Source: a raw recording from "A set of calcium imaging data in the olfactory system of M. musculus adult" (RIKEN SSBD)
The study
In vivo two-photon GCaMP imaging of sensory neuron cell bodies, their axon terminals in glomeruli, and mitral/tufted cells in adult mice, comparing activity during nasal airflow and during odors at several dilutions.

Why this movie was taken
It is one trial of a concentration series that also includes 'Hex' dilutions and a blank. The mouse is tracheotomized and artificially sniffed, one cycle per 0.6 s (inferred). GCaMP3 reports calcium in mitral/tufted cells (dendrites in glomeruli, inferred). Odor: butyric acid 1:300, read from the file label. Stimulus times are not recorded; onset at about 55 s is inferred from sampled trials of this series. Both panels show the same 509 x 24 µm strip, 0.66 µm per pixel. Top: fluorescence, gray. Bottom: dF/F against the mean of 48-53 s, blurred; black no change, red +30%, yellow +80%, white +150% or more, blue -25%, cyan -50%. 207 frames, 0.106 s apart, each the mean of 3 scans, cover 48.0-69.8 s of a 73 s recording. Motion and bleaching are not corrected; detector offset is not subtracted.

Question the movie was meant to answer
Does fluorescence in this strip change around the odor period, and if so where, when and how much?

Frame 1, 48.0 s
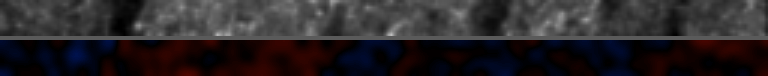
The strip crosses the olfactory bulb of a living mouse, probably at the glomerular layer, where mitral and tufted cells spread their apical dendrites. Each glomerulus collects axons from sensory neurons expressing one odorant receptor type. These axons release glutamate onto the dendritic tufts, and local interneurons restrain both partners. Excitation admits calcium through NMDA receptors and voltage-gated channels, and GCaMP3 brightens as it binds that calcium, lagging the spikes by a fraction of a second.

Artificial sniffing draws air through the nose about every 0.6 s. In other work, airflow alone can drive these cells, because some sensory neurons also respond to mechanical pressure. Butyric acid, expected near 55 s, will test which glomeruli carry its receptors' input and whether others are inhibited.

For now the cells are at rest or under airflow drive only. Grainy GCaMP-bearing neuropil forms broad patches separated by dark gaps, probably blood vessels or glomerular borders. Calcium signal lies close to baseline, slightly above it in a broad patch left of centre and at the right end, and slightly below it in between and at the left end. One frame cannot separate sniff-coupled activity from noise or slight tissue movement.

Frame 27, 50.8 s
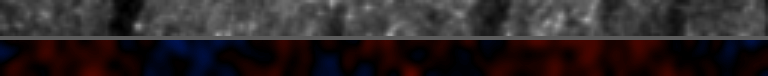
The mitral and tufted cells remain in their baseline state, but their calcium already beats with the artificial sniff. GCaMP3 fluorescence swings about 4-8% either side of rest, with lows near 48.1, 48.7, 49.4, 49.9 and 50.5 s in nearly all neuropil, and no glomerulus departs lastingly from its neighbours. The broad patch left of centre and the right end peak roughly 0.1 s after the patch before the right end, with the left end and centre in between. The contrasts at 48.0 s were therefore mostly differences of timing within one cycle, not stable differences between glomeruli.

In other work, the pressure sensitivity of sensory neurons is held to be the main source of breathing-locked activity in the bulb (PMC8007577), so each inhalation probably brings a pulse of glutamate. A focus shift from pulse or breathing could also dim many glomeruli, but it would not readily give each territory its own delay. An odor response must outlast a sniff and favour particular glomeruli.

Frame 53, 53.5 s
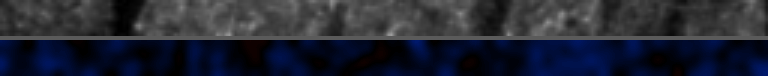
The mitral and tufted cells are still waiting for odor, and their calcium keeps beating with the sniff rather than settling in any one glomerulus. GCaMP3 fluorescence is low along most of the strip near 51.2, 51.8, 52.3, 53.0 and 53.5 s and rises above rest between, so the cycle stays at 0.6 s and no slower swing is needed.

Each inhalation probably excites sensory terminals, after which the dendrites clear calcium. The bright processes and dark gaps hold position to well under a micrometre, which rules out sideways drift as the source, though a focus shift from breathing could still dim many glomeruli at once. The rise near 52.1 s looks strongest in the broad patch beside the left gap, at 8-9%, partly because this patch peaks about 0.1 s later than the tissue before the right end, which is already falling. By the 52.7 s peak its advantage is gone, so it does not mark a glomerulus more sensitive to airflow.

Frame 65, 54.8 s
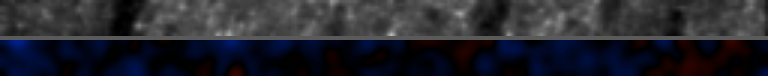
The bulb is still at baseline, and the sniff-paced calcium beat continues unchanged. GCaMP3 fluorescence is low along most of the strip at 53.5 s, above rest in most neuropil by 53.8 s, low nearly everywhere at 54.1 s, up again at 54.3-54.5 s and low by 54.7 s.

Matching the sniff does not by itself prove airflow-driven spiking, because tissue pulsation could keep the same tempo. The fall near 54.0 s, spread over about 0.3 s, is within reach of GCaMP3, whose calcium signal halves in roughly 0.13 s at body temperature (from PMC4630588). The delays favour calcium as well: each territory keeps its own timing, changing at its borders, as in a blank trial of the same strip. In other work, tufted and mitral cells also follow the sniff at different phases (PMC7378796).

The right end stays slightly raised at 54.6 s and near rest at 54.8 s while the left end is already low. That is its usual late place in the cycle, so no odor response is evident yet.

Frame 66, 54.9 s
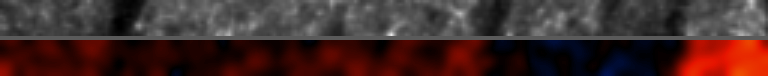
Butyric acid has probably reached its receptors, and the mitral/tufted dendrites at the right end of the strip are the first to respond. Within one 0.1 s step, GCaMP3 there climbs from near baseline to roughly 30% above it, far beyond the earlier sniff beat. The signal fills the neuropil up to the last dark gap and stops there, as expected if one glomerulus receives a synchronous glutamate volley from its sensory axons and its dendrites admit calcium together. A focus shift would hardly brighten one side of a gap so much and spare the other.

Most neuropil farther left is only weakly raised, which fits the shared sniff-period beat, since its last low was near 54.7-54.8 s. The patch just across the gap stays at or slightly below baseline; local interneurons could be holding it down, but a dip this small is within the noise. The timing matches the inferred onset, though one frame cannot show whether the rise lasts.

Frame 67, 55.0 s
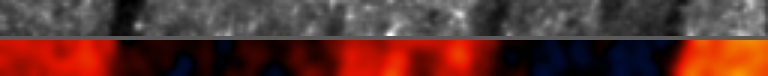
Butyric acid is now recruiting more glomeruli, about 0.1 s after the first. The right-end dendrites keep loading calcium, with GCaMP3 now about 45% above baseline, so that rise is no one-frame flicker. Two more territories have jumped to about 25%: the left end, up to its gap, and the right half of the broad central neuropil. The weak rise I assigned to the sniff there at 54.9 s was probably partly the start of these responses.

The central response ends sharply where no wide gap divides the tissue, suggesting two glomeruli abut there and only one receives strong receptor input. In trials with the 'Hex' odor, the neighbour to its left responds strongly as a whole, up to this same line, which supports that reading. Here it has fallen back near baseline, and the patch before the right end stays slightly below it. Such selectivity argues against a shared focus shift. The later glomeruli may have less sensitive receptors that reach threshold later as odor builds up. The quiet ones may lack input or be restrained by interneurons; the small dip cannot tell which.

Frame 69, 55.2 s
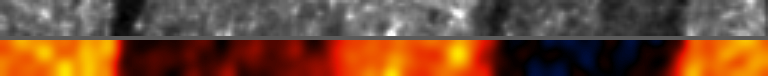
The late-starting glomeruli have now caught up with the first, so butyric acid is driving three territories strongly at once. In about 0.2 s, GCaMP3 in the left-end dendrites climbs from roughly 25% to 60% above baseline, and the right half of the central neuropil reaches about 50%, with small spots near 65-70%. The right end gains little, slowing near 55%. Its glutamate drive may be easing, or interneurons may be restraining it. My suggestion that later glomeruli have less sensitive receptors is therefore weakened: the left end started later yet now matches or slightly exceeds the right.

Within the central glomerulus, a weakly active pocket fills in to about 40% but still trails its surroundings, probably because its dendrites receive less input or a non-responding structure dilutes the signal. The quiet territory to its left rises only about 10%, near the range of its sniff beat, and the patch before the right end stays near or slightly below baseline, so the selectivity holds.

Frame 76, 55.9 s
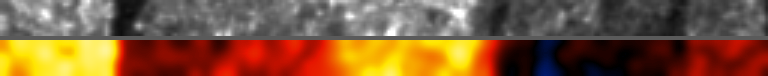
The glomeruli now follow different courses under the same odor. At the right end, the first to respond, dendritic calcium peaks at roughly 65% above baseline at 55.3-55.4 s, then falls to 15-20% by 55.9 s. That fall is about as quick as GCaMP3 usually releases calcium, so excitation there has probably stopped abruptly. Interneurons may be silencing the dendrites or their sensory terminals, or the receptor input itself was brief; calcium cannot separate these.

The left end meanwhile climbs to about 90%, with parts near 110%, and the central glomerulus pauses near 50% at 55.2-55.3 s, then steps to about 70% by 55.6 s and holds. That second step could come from a new inhalation. A focus shift cannot explain such opposite changes.

The territory left of centre, which I called quiet, reaches about 25% at 55.3-55.4 s, dips to 10%, then rises again to about 20%, most strongly in the half nearest the central glomerulus. It probably receives weak, sniff-paced input, with some glow from its bright neighbour possible at the border. The patch before the right end stays near baseline, with no convincing inhibition.

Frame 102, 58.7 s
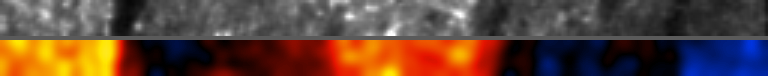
The right-end glomerulus, first to be excited, is now held below its resting state, and its sniff beat has vanished with it. Its dendritic calcium passes just under baseline by 56.3 s and settles about 14% below by 57.2 s. Before the odor it swung about 6% either side of rest with each inhalation; now it stays within about 1% while the other territories keep beating. Ending excitation would only return it to its resting beat, so its ongoing drive, probably airflow-paced, has been cut. The loss stops at the last gap, arguing against a focus shift or general bleaching, and such selective silence suggests its earlier beat was mostly calcium. Interneurons could be silencing it, but in other work suppressed mitral/tufted calcium nearly always comes with reduced glutamate input (PMC8059884).

The left end holds about 80-90% until 57.7 s, then slips to about 65%. The central glomerulus sags more, from about 70% at 57.3 s to 45%. Receptor adaptation, growing inhibition or fading odor could each explain these declines.

The territory left of centre beats between 5 and 20%, its weak drive waning, while the patch before the right end shows no change beyond its own beat.

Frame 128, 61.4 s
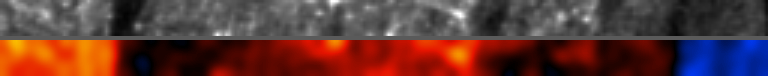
The two excited glomeruli are losing drive, each still beating with the sniff, while the right-end glomerulus stays suppressed and flat. In the left-end dendrites, GCaMP3 slips from about 65% above baseline to 40-50% by 61.0-61.4 s. This takes seconds, much slower than the indicator releases calcium, so input is probably weakening rather than stopping. In the 'Hex' trials of this strip, the left-end and central responses last until about 62 s, so if the odor schedule is shared, butyric acid is probably still present. That favours receptor adaptation, depressed glutamate release or growing inhibition over washout.

The central glomerulus declines from 45-50% at 59.1 s to about 25% at 61.4 s, with a few brighter processes. Highs near 59.7, 60.4 and 60.9 s and lows near 60.1, 60.7 and 61.2 s follow the sniff. Its neighbours are raised at those lows because the central glomerulus now peaks almost 0.2 s after the tissue left of centre, whereas before the odor it led slightly.

The right end remains about 15% below rest, without recovery or beat. Left of centre, lows at 60.5 and 61.0 s surround a high at 60.7 s, so it shows no lasting inhibition.

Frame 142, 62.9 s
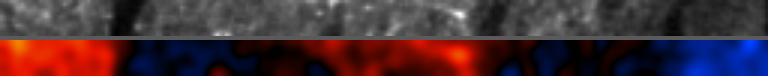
The two excited glomeruli keep relaxing toward rest, with nothing suggesting renewed odor drive. The left-end dendrites hold GCaMP3 near 45-50% above baseline until about 62.0 s, then slip to about 30-35% by 62.9 s. The central glomerulus eases from about 25% to 15-20%. Its calcium persists best in a bright process at its right edge, which falls only from about 40% to 30%, perhaps one dendrite with stronger input or slower clearance. The left-end drop comes at about the time odor responses end in the 'Hex' trials of this strip, so odor washout could now add to adaptation, though the stimulus end is unrecorded.

Left of centre, the average odor drive is nearly spent, but the dendrites still beat with the sniff, reaching 5-8% above rest at 62.0 and 62.5 s and touching rest or just below between. The patch before the right end beats in step with it. These shallow lows are therefore troughs of the cycle and not mild inhibition.

The right-end glomerulus remains about 16% below rest, now for some six seconds, and shows no beat. Its suppression, or the loss of its own sensory drive, is outlasting much of the neighbouring excitation.

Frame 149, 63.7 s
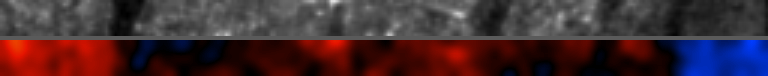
The left-end glomerulus is still losing excitation, and its mitral/tufted dendrites drop from about 30% to 20-25% above rest. The low at 63.6 s, near 20%, is the trough of a sniff cycle that runs about 0.1 s behind the neighbouring neuropil, which is why it continues while that tissue already brightens. Successive troughs still deepen, from about 27% at 63.0 s to 20% at 63.6 s, so real decline continues beneath the beat. The central glomerulus fades from about 16% to 10%, and its persistent bright process weakens too, from about 30% to 20%. That suggests slower clearance or stronger input there, not separate sustained firing.

Left of centre and before the right end, calcium is low at 62.9 s, slightly raised at 63.1 s, low at 63.5 s and raised again by 63.7 s. This 0.6 s tempo is the sniff beat, which has continued through the odor response.

The right-end glomerulus stays about 16% below rest with no beat of its own, even as its neighbour rises, so whatever suppresses it or withholds its drive still persists.

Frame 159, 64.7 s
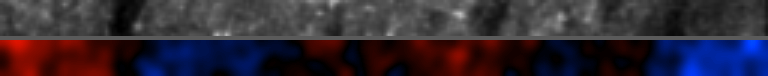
The left-end and central glomeruli keep only a remnant of odor-evoked calcium, and most change here is the sniff beat. GCaMP3 in the left-end dendrites is about 25% above baseline at 63.8 s, falls to 13% at 64.2 s, rebounds to about 20% by 64.4 s and is near 13% again at 64.7 s. The latest low therefore need not be further decay. The central glomerulus is about 14% at 64.0 s and eases to about 5% at 64.7 s, its bright process falling from 23% to 13%.

The territories do not waver in step, because each follows the sniff with its own delay. The dendrites left of centre and before the right end peak first, the left end nearly 0.1 s later and the central glomerulus nearly 0.2 s later. Before the odor, the left end and centre instead peaked ahead of the tissue left of centre. The two glomeruli that butyric acid excited most have thus shifted later in the cycle, which uneven tissue movement would hardly produce. Lingering input, inhibition or slower clearance could delay them.

The right-end glomerulus stays about 16% below rest, without a beat, so its suppression or lost drive has not lifted.

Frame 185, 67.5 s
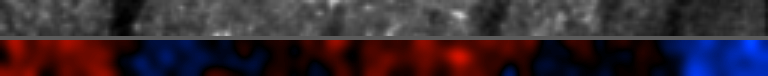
The two odor-excited glomeruli have nearly finished relaxing and now carry a small calcium residue on which the sniff beat rides. Averaged over each cycle, the left-end dendrites sink from about 16% above baseline to 8-10%, so the decline has slowed but not stopped. Their highs reach 20% at 65.0 s and 13% at 67.5 s, and their lows deepen from about 11% to 4%. The central glomerulus beats between about 5 and 12%. Weak lingering input, slow clearance or slow drift could each sustain these averages.

Near 66.1 s the bright central process dims while the tissue before the right end brightens, and both reverse by about 66.4 s. This is the sniff beat with the central glomerulus running about 0.2 s late, so it need not involve tissue movement.

Left of centre, the dendrites average about 2% below rest, and 4% below in the half beside the left gap, with brief returns to rest or above at each sniff. So small a dip could be slow drift or mild inhibition. The right-end glomerulus stays 16-17% below rest without a beat, now for ten seconds. Its neighbours keep their brightness and rhythm, which makes general bleaching unlikely and points to suppression or lost drive.

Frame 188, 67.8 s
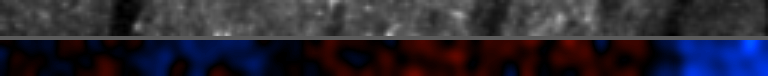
The left-end glomerulus touches rest for the first time since the odor response began, at the trough of a sniff cycle. Its dendrites fall in steps over 0.3 s, from about 13% above baseline to a patchy mixture around zero. That is half a sniff cycle, and GCaMP3 can release a signal this small in that time. The three troughs before it reached about 6%, 5% and 4%, so the odor-evoked residue under the beat is still draining away.

The central glomerulus keeps a little calcium, easing from about 10% to 4% as its bright process dims from 18% to 7%. The patch before the right end instead rises slightly above rest by 67.8 s, as it has been doing ahead of the left end in each cycle. These opposite changes fit glomeruli following one sniff at different delays.

The dendrites left of centre stay 2-5% below rest. The right-end glomerulus remains 16-17% below, untouched by the beat, so its suppression or lost drive persists.

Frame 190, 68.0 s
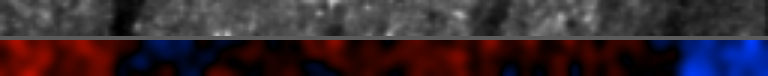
The left-end glomerulus regains its calcium signal, so the touch on rest was the trough of its sniff beat and not the end of its activity. GCaMP3 in its dendrites climbs from around zero at 67.8 s to about 4% above baseline at 67.9 s and 13% at 68.0 s, filling the territory up to the gap.

A fall over 0.3 s followed by this rebound fits the 0.6 s sniff, with a new inhalation probably delivering airflow drive or leftover odor to its sensory axons. The other beating territories join at their own times. The patch before the right end peaks first, at about 7% at 67.9 s. The dendrites left of centre return to rest by 68.0 s, and the central glomerulus, about 2% at 67.9 s, is only starting to rise. The rise is therefore shared but staggered, as sniff-paced input to different glomeruli would be.

The right-end glomerulus shares none of this rebound and stays about 16% below rest. Shared tissue pulsation would be expected to move it as well, so the rebound elsewhere is more likely calcium.

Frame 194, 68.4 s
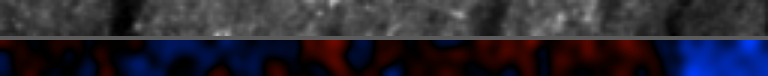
The left-end glomerulus completes another sniff-paced cycle of calcium entry and clearance. GCaMP3 in its dendrites eases from about 13% above baseline at 68.0 s to 8% at 68.2 s and about 1% by 68.4 s, 0.6 s after the previous trough. The earlier rise took about 0.2 s and this fall about 0.4 s, the asymmetry expected when a brief glutamate volley is followed by slower calcium clearance. GCaMP3 itself halves its signal in roughly 0.13 s at body temperature (from PMC4630588), fast enough to follow. Averaged over the sniff, this glomerulus retains only a small excess.

The patch before the right end keeps its earlier phase, dipping slightly below rest at 68.2 s and rising to 4-5% by 68.4 s as the left end bottoms out. The central glomerulus runs last, near 9% at 68.1 s and falling to about 1%, while the dendrites left of centre dip to 6% below rest and start back. The right-end glomerulus stays about 16% below with no sniff rhythm, so tissue pulsation alone is a poor explanation for the beat beside it.

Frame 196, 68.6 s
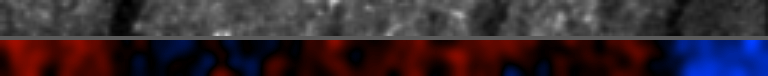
The left-end glomerulus begins another calcium cycle on schedule, its dendrites still following the sniff. GCaMP3 there climbs from near zero at 68.4 s to about 9% above baseline at 68.5 s and 11% at 68.6 s, close to the previous peak 0.6 s earlier. A new inhalation probably makes its sensory axons release another pulse of glutamate, driven by airflow or leftover odor.

The rise spreads along the strip in a fixed order. The patch before the right end reaches about 6% at 68.5 s, most near the last gap, and part of it eases while the left end still climbs. The dendrites left of centre also peak at 68.5 s, just above rest, and the central glomerulus follows last, from about 1% to 7%. Leads of about 0.1 s are one frame here, but they recur from cycle to cycle, so different glomeruli probably receive or integrate the sniff at different delays.

The right-end glomerulus stays about 16% below rest, untouched by the new cycle.

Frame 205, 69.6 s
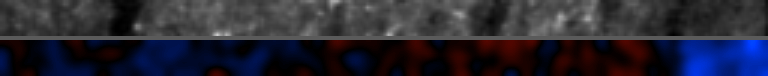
The left-end glomerulus runs through a further rhythmic cycle, and its lows at 67.8, 68.4, 69.0 and 69.6 s keep the 0.6 s sniff interval. GCaMP3 in its dendrites falls from about 11% above baseline to near zero at 69.0 s, regains about 10% by 69.2 s, stays near 8% at 69.4 s, then drops to zero or slightly below by 69.6 s. The average odor-evoked residue is small.

The rise again takes about 0.2 s and the whole fall about 0.4 s, as in the cycles before, which fits a brief input followed by calcium clearance. The last part of the fall is quick, but within what GCaMP3 can follow.

The central glomerulus follows later, between about 1 and 9%. The patch before the right end again leads, peaking at 69.1-69.2 s, fading by 69.4 s and recovering as the left end bottoms out, so the difference in sniff timing holds over another cycle. Dendrites left of centre beat between 5% below rest and rest, and the right-end glomerulus stays 16% below, with no rhythm. A pulsation shared by the tissue would be unlikely to spare it so completely.

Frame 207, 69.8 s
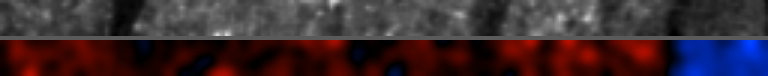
Nearly all the glomeruli gain calcium signal as the next sniff cycle begins, with the right-end glomerulus the exception. GCaMP3 rises first in the patch before the right end, to about 8% above baseline at 69.7 s and 11-12% at 69.8 s, somewhat above its recent peaks. The left-end dendrites follow, from about zero to 9%, and the central glomerulus, last in the order, has only reached about 5%. The movie ends before the later territories would peak, so the full size of this cycle is unknown.

Dendrites left of centre swing from about 3% below rest to 4% above, which shows they can still be driven past their resting level. Airflow-driven glutamate release probably accounts for most of this rise, because it keeps the same order between glomeruli as before; some shared tissue pulsation cannot be excluded.

The right-end glomerulus remains about 16% below rest and without a sniff beat. Its suppression or lost drive, which began within two seconds of its odor response, has not recovered by the end of the movie.

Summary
Sensory axons sharing a receptor type converge on each glomerulus and release glutamate onto mitral/tufted dendrites, while interneurons restrain both partners; GCaMP3 reports the dendritic calcium that results. From 48 to 54.8 s every territory beat with the 0.6 s sniff, by 3-6% either side of rest, each with its own delay of up to about 0.1 s. At 54.9 s the right-end glomerulus was excited, joined by 55.0 s by the left-end and central glomeruli. Their courses then diverged. The right end peaked near 65% at 55.3-55.4 s, crossed below rest by 56.3 s, lost its sniff beat and stayed 14-17% below from 57.2 s to the end. The left end reached about 90% and the central glomerulus 70-75%, then both declined over seconds. The decline began by about 58 s, before 'Hex' responses in the same strip end near 62 s, so receptor adaptation, synaptic depression or growing inhibition are more likely than odor washout at first. By 67.5 s little excess remained and sniff beating continued everywhere but at the right end.

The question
Yes, fluorescence changes around the inferred odor time, and the movie shows clearly where, when and how much. Baseline frames such as 48.0 s lack the pattern; at 55.0 s three territories rise with sharp borders, the right end already near 45%. At 62.9 s the left end is still about 30% up and the central glomerulus about 15%, while the right end is about 16% below rest, as it remains at 69.8 s. Left of centre the response was weak and sniff-paced, near 25% at most, and the patch before the right end showed none beyond its beat. The blank trial shows no such rise, only shifts of a few percent up to about 8%, and its right end stays near rest with its beat intact. This supports odor as the cause and argues against bleaching. Stimulus times remain unrecorded, and unsubtracted offset makes percentages approximate.

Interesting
First, the right-end glomerulus switches from excitation to suppression lasting at least 13 s, and its sniff beat drops from about 6% to 0.2%. The same territory stays excited throughout 'Hex' odor and keeps its beat afterwards, so the silence depends on the odor. Confidence in the switch is high. Its cause is open: interneuron inhibition, or loss of sensory glutamate, which in other work accompanies nearly all mitral/tufted calcium suppression (PMC8059884). Imaging glutamate and dendritic calcium together, with local GABA receptor blockers and longer recordings, would separate these.

Second, response order does not predict strength: the right end leads by about 0.1 s, yet the left end grows larger and lasts longer. Receptor kinetics or inhibition may shape each glomerulus. Confidence is moderate from one trial; repeats across dilutions and faster imaging would test it.

Third, butyric acid reorders the sniff beat. The left-end and central glomeruli peaked 0.05-0.07 s ahead of the territory left of centre before odor, and about 0.1 and 0.2 s behind it afterwards, until the movie ends; in the blank the order held. Lingering odor input, inhibition or slower clearance could delay them. Confidence in the shift is good, in its cause low. The beat's loss in one glomerulus and its border-locked delays favour calcium over tissue pulsation. Stopping nasal airflow, or imaging a calcium-insensitive marker, would confirm this.

